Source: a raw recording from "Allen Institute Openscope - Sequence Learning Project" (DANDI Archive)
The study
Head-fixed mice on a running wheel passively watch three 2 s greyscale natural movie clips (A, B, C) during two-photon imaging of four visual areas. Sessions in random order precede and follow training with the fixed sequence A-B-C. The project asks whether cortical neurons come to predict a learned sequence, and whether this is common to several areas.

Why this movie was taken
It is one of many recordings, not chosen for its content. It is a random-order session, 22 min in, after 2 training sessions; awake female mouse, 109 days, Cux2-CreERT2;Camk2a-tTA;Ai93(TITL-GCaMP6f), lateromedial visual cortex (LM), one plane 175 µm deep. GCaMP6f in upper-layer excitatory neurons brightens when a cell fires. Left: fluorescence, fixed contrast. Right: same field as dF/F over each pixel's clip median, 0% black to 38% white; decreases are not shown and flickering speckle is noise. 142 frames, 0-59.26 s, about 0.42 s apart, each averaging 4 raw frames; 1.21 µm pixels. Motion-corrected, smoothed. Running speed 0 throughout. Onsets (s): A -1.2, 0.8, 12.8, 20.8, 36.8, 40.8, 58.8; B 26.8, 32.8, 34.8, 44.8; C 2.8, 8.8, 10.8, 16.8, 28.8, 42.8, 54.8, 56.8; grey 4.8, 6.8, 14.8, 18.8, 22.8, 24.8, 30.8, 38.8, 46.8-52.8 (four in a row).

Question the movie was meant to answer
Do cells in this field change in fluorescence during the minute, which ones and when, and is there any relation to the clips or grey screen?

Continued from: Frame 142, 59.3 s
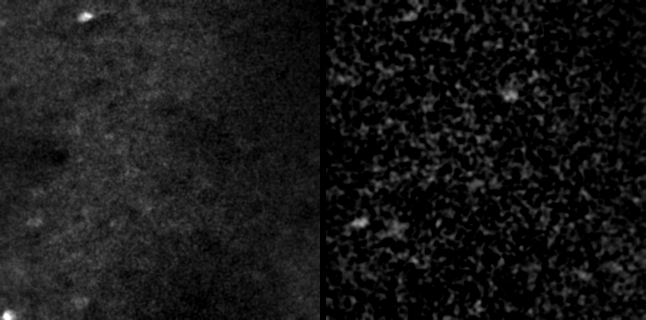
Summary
In LM's layer 2/3, excitatory neurons combine input from V1 and elsewhere, while inhibition usually keeps most of them below threshold. Spikes admit calcium, which brightens GCaMP6f and fades as calcium is cleared; brief bursts here typically keep about a quarter of their signal one 0.42 s frame later. Over the minute, firing is sparse and passes between scattered cells, but several fire at a fixed moment of one clip. A lower-left neuron is active in all eight Cs, 0.4 to 1 s after onset. A low-right neuron (0.4 to 1 s) and one just above centre (0.6 to 1.3 s) are active in all five full As. An upper-left neuron is active in all four Bs at 0.4 to 0.9 s, weakly in the third, and a small low-right cell late in all four. The whole field also brightens and dims along a repeatable course in each clip, probably a shared neuropil response; nothing in the tissue's static structure points to focus shifts, though small ones cannot be excluded. During the long grey, firing is rare until 52.1 s. The upper-edge neuron then fires from 52.5 s, its dendrites fill with calcium at 53.0 s, and its soma stays raised for about 6 s.

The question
Yes. Individual cells change and some are clearly related to the clips. Of 41 bodies screened, six followed clip timing better than all 500 shuffles of the clip order: the C neuron (3.4, 9.7, 11.3, 17.7, 29.4, 43.7, 55.5, 57.6 s), two A neurons (low right 1.3, 13.4, 21.4, 37.4, 41.6 s; above centre 1.7, 13.9, 21.9, 37.8, 42.0 s), and three B neurons (early: 27.3, 33.6, 35.7, 45.4 s; late: 28.2, 34.5, 36.1, 46.2 s; near the upper left corner, 28.6, 34.5, 36.6 s). Response size varies, and the low-right A cell also fires at 44.6-45.0 s. In mouse V1, natural movies likewise evoke sparse, precisely timed firing episodes (PMC8397750). Other cells fire without a clip: the upper-edge neuron, the small neuron of 52.1 s, the 25.2 s group, and a lower-left cell at 7.6 and 32.4 s. Learned expectation cannot be judged from one random-order minute.

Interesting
1. The upper-edge neuron is bright at rest, rises at 20.6 s, and stays raised for about 6 s after 52.5 s, with a second rise at 57.2 s. It may spike in prolonged bursts, or high indicator expression may slow its decay; the second rise favours repeated spiking. The burst is fairly certain, the cause is not. A z-stack checking for indicator-filled nuclei, and cell-attached recording, would separate these.

2. In the lower-left pair, one neuron fires with every C while its touching neighbour brightens clearly only once, at 18.9 s. This fits mixed tuning among neighbours in mouse visual cortex. I am fairly confident; separate cell traces over many repeats would test it.

3. Another lower-left neuron fires as A begins at 0.8, 13.0 and 37.0 s, each time after another clip, but not at 20.8 or 40.8 s, after grey. It may respond to particular transitions, which would matter for sequence coding, but five cases could be chance. Its response to A sorted by the preceding clip across the whole session would decide.

